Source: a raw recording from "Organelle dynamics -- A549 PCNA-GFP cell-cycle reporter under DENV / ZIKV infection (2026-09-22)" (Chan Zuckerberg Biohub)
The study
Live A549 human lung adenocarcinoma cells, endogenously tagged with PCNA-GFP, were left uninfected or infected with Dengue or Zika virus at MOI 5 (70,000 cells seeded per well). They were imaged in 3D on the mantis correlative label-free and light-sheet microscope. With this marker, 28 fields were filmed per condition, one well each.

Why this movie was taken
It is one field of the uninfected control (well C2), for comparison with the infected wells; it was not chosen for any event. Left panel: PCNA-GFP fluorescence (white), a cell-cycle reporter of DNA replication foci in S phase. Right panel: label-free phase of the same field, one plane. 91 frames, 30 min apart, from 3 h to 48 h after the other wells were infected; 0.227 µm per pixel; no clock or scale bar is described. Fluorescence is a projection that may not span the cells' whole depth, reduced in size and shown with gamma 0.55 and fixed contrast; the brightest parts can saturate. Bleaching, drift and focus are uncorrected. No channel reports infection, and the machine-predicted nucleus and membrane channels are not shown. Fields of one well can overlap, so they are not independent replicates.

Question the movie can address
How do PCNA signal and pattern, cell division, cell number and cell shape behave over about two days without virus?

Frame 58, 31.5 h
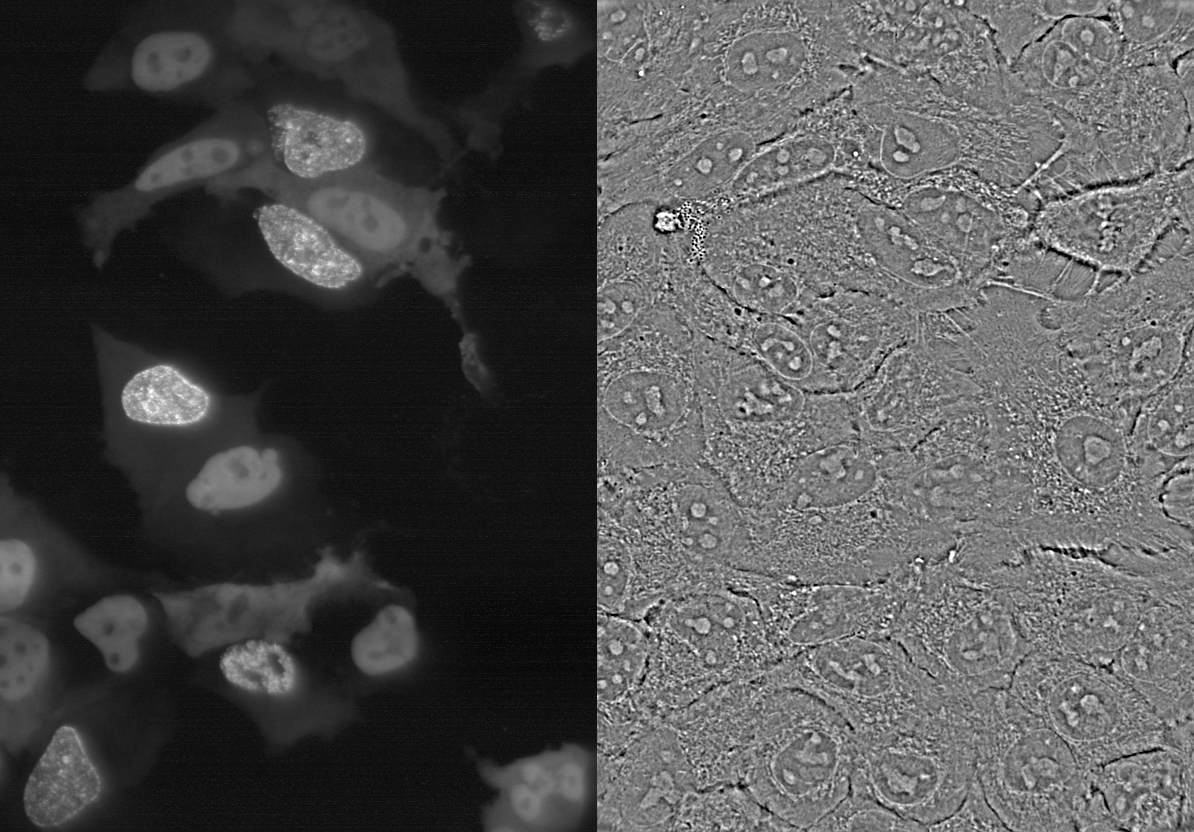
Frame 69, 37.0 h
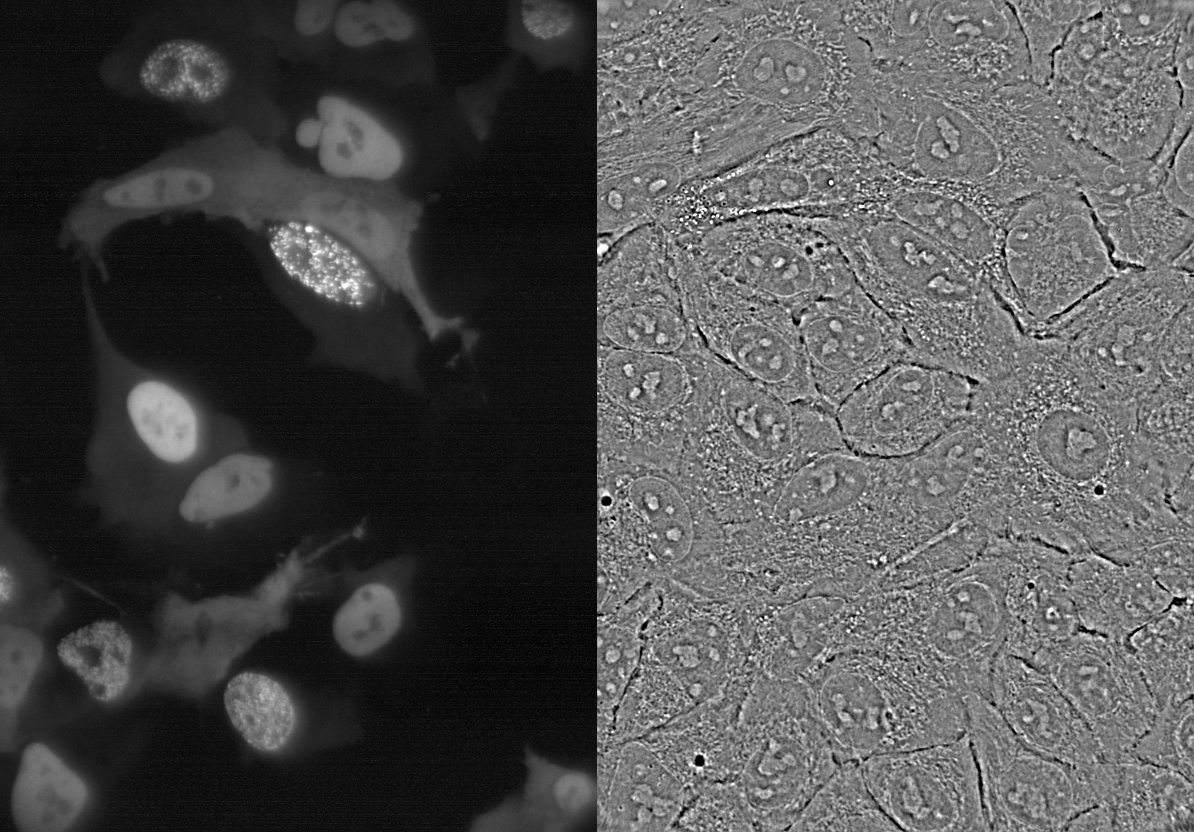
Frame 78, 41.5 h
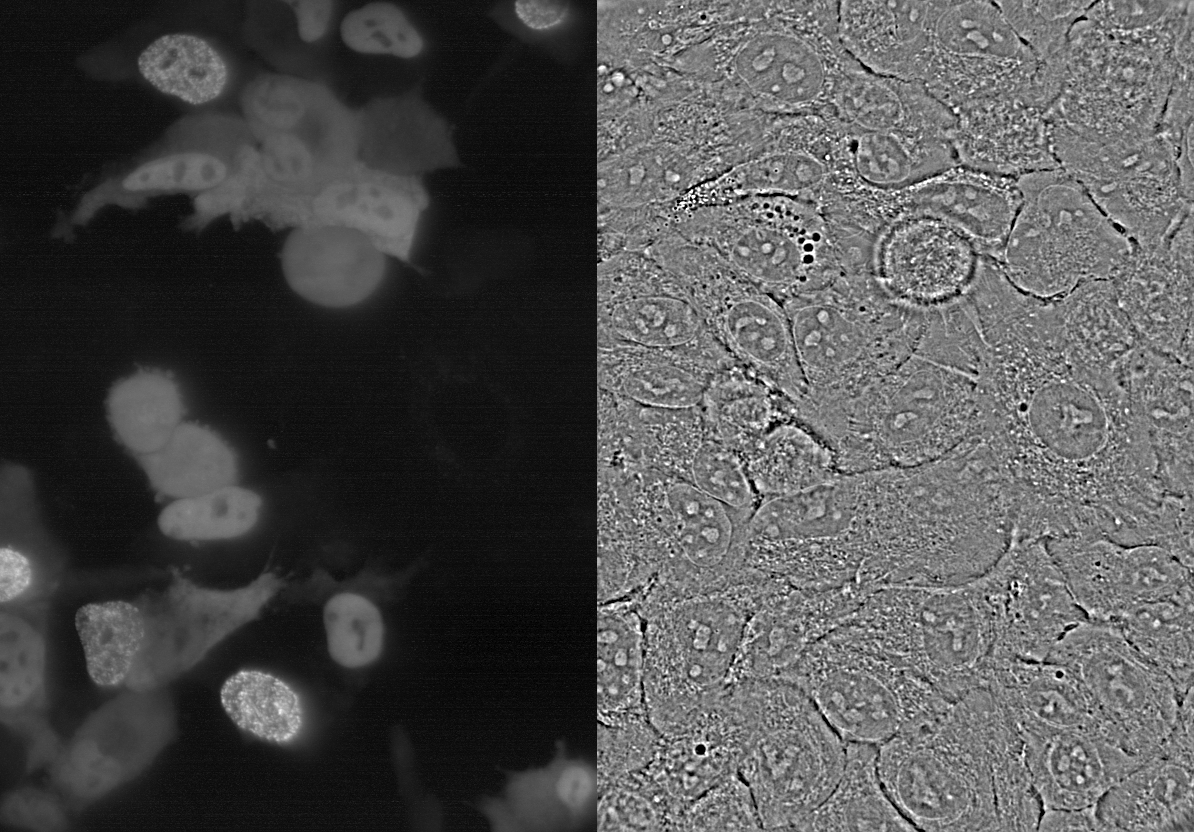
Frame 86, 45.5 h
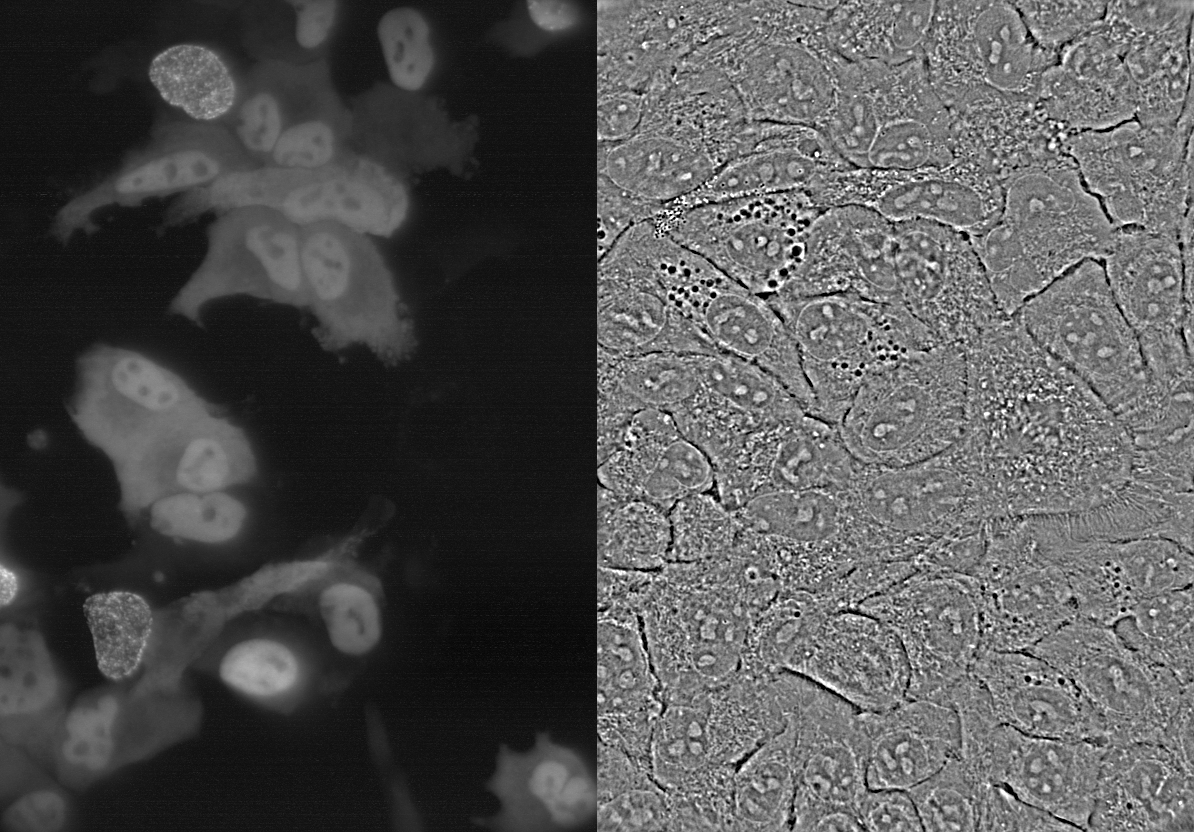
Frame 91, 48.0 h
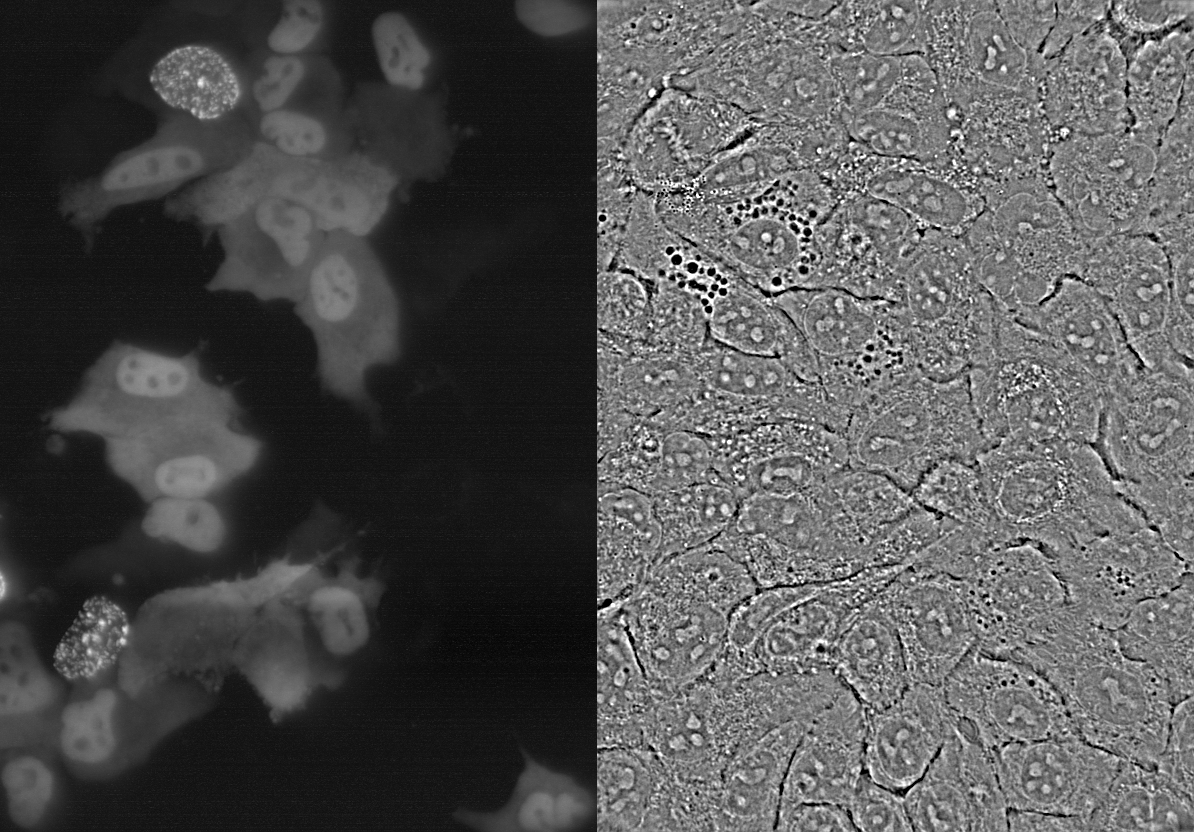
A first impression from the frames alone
Possible grossly unequal division: two nuclei on one side, a dim cell without an evident nucleus on the other. Seen: the cell rounds at 40 h and splits at 40.5 h. By 41.5 h two small nuclei re-form side by side, and they remain adjacent at 44-46.5 h. The flat dim area on the other side still shows no PCNA-bright nucleus at 48 h. Inference: both chromosome masses may have gone to one daughter, leaving an anucleate partner. The mother nucleus was already irregular. Overlap with neighbours could also create this appearance.

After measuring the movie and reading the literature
Dividing cell sheds a piece without visible nucleus
In one division of an uninfected lung cancer cell, both new nuclei appeared on one side, while the other side became a flat piece of cytoplasm with no visible nucleus that stayed spread for at least 7 hours.

The claim rests on one division. Two tests it needs are missing: a membrane test between the two nuclei, and a DNA or z-stack test for a nucleus in the other piece. The profiles I tried were inconclusive and mostly missed the cleft of an ordinary sister pair.

What is seen is clear. The mother had a lobed, budded nucleus through S phase. It loses its nucleoli at 39.5 h and is round at 40 h. At 40 h the ground to its east is empty, about 1.5 units above background; at 40.5 h a blebbing body lies there, reading about 37. The mother's flat cytoplasm had already left that spot, so the body most likely came from the dividing cell and not from a tail left at rounding.

By 41.5 h two nuclei with envelopes have re-formed in the western body and remain neighbours to 48 h. The eastern body spreads to roughly 350-440 µm², keeps a ruffled margin, and is bounded by a phase edge and a fluorescence step. By eye it has no envelope or nucleolus, and discs over its centre read 18-66, against 99-188 on the true nuclei. Two other nucleus detectors, disc/ring contrast and phase texture, failed on true nuclei and are not counted. The total PCNA signal did not balance across mitosis, so the shares are rough.

A neighbour dividing at about 41.5-42 h gives one nucleus per side with a cleft visible by eye; no cleft is seen in the western body. That is one control.

The best reading is a misplaced cytokinesis leaving a binucleate cell and a cytoplast (about 65%). The main rival is two ordinary daughters with a hidden partition, plus a shed piece. The fluorescence projection may not span the cell and phase is one plane, so a hidden nucleus or partition is possible; a nucleus staying hidden for 16 frames is less so. Mechanism is untested; a turned spindle is only a lead.

No clear second case was found in same-well movies, three screened hourly and one barely sampled, without counting divisions. Prolonged mitosis and multinucleate cells occur in this well, so abnormal division is not exceptional.

The record says nothing on this. The nearest paper opened shows blebbing, ectopic furrows and unequal daughters after EB1 disruption. Papers I recall as closer could not be opened, so I treat this as a single instance of a known kind of failure.

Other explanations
1. Two normal daughters with a hidden partition, plus a shed third cytoplasmic piece. For: the nuclei touch; the partition test failed to be decisive. Against: no cleft by eye at frames 78-83, against one visible in the control pair. About 23%. The piece would still lack a nucleus.

2. Unrelated dim or unlabelled neighbour. For: many cells here are dim or unlabelled. Against: empty at frame 75, blebbing beside the mitotic cell at frame 76, no phase nucleus. About 4%.

3. Hidden nucleus: the projection may not span the cell and phase is one plane. Against: sister and neighbour nuclei show in the same plane, over 16 frames (76-91). About 5%.

4. Cytoplasm left behind at rounding. Against: the place is empty after rounding, at frame 75. About 2%.

5. Splice, drift or saturation: neighbours continue smoothly and the dim body is far from saturation. Under 1%.

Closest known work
Nearest opened: PMC3244432 (passages). EB1 antibody or fragment in mitotic NRK-52E cells gives anaphase blebbing, uneven pole movement, ectopic furrows and daughters of unequal size. Same: blebbing, uneven division. Differs: injected cells; no anucleate daughter in the passages read. Left as new: only a single instance of a binucleate body plus a lasting nucleus-free piece in an untreated A549 cell.

PMC8065111 (passages): polar cortex, blebs and unequal pressure destabilise the furrow in HeLa; a possible mechanism only.

PMC4910772 (passages): live imaging of binucleation by carbon nanotubes; no match for anucleate or enucleated.

PMC4557309 (word search): no match.

PMC544570 (abstract only): NRK cells cut in anaphase or telophase by microsurgery.

From memory, untested: Rankin & Wordeman 2010 (the id tried, PMC2911670, was not in the collection); anillin or septin loss; Sedzinski 2011. These may well report the same outcome.

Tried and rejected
Line profiles between the nuclei: lines crossed nuclei and neighbours and mostly missed the control's known cleft, so their silence does not count. Phase local SD and disc/ring ratio: failed on true nuclei, not used. PCNA conservation: round-cell totals of 728 at frame 75 and 603 plus 187 at frame 76 do not match the G2 nuclear total (1101-1235) or the later sum (about 1260-1360); overlap, partial-depth projection and gamma make this test unusable. Contact sheets had wrapped background speckle; cells were readable. Sheets of 0045, the main movie and late 0213 could not be shown.

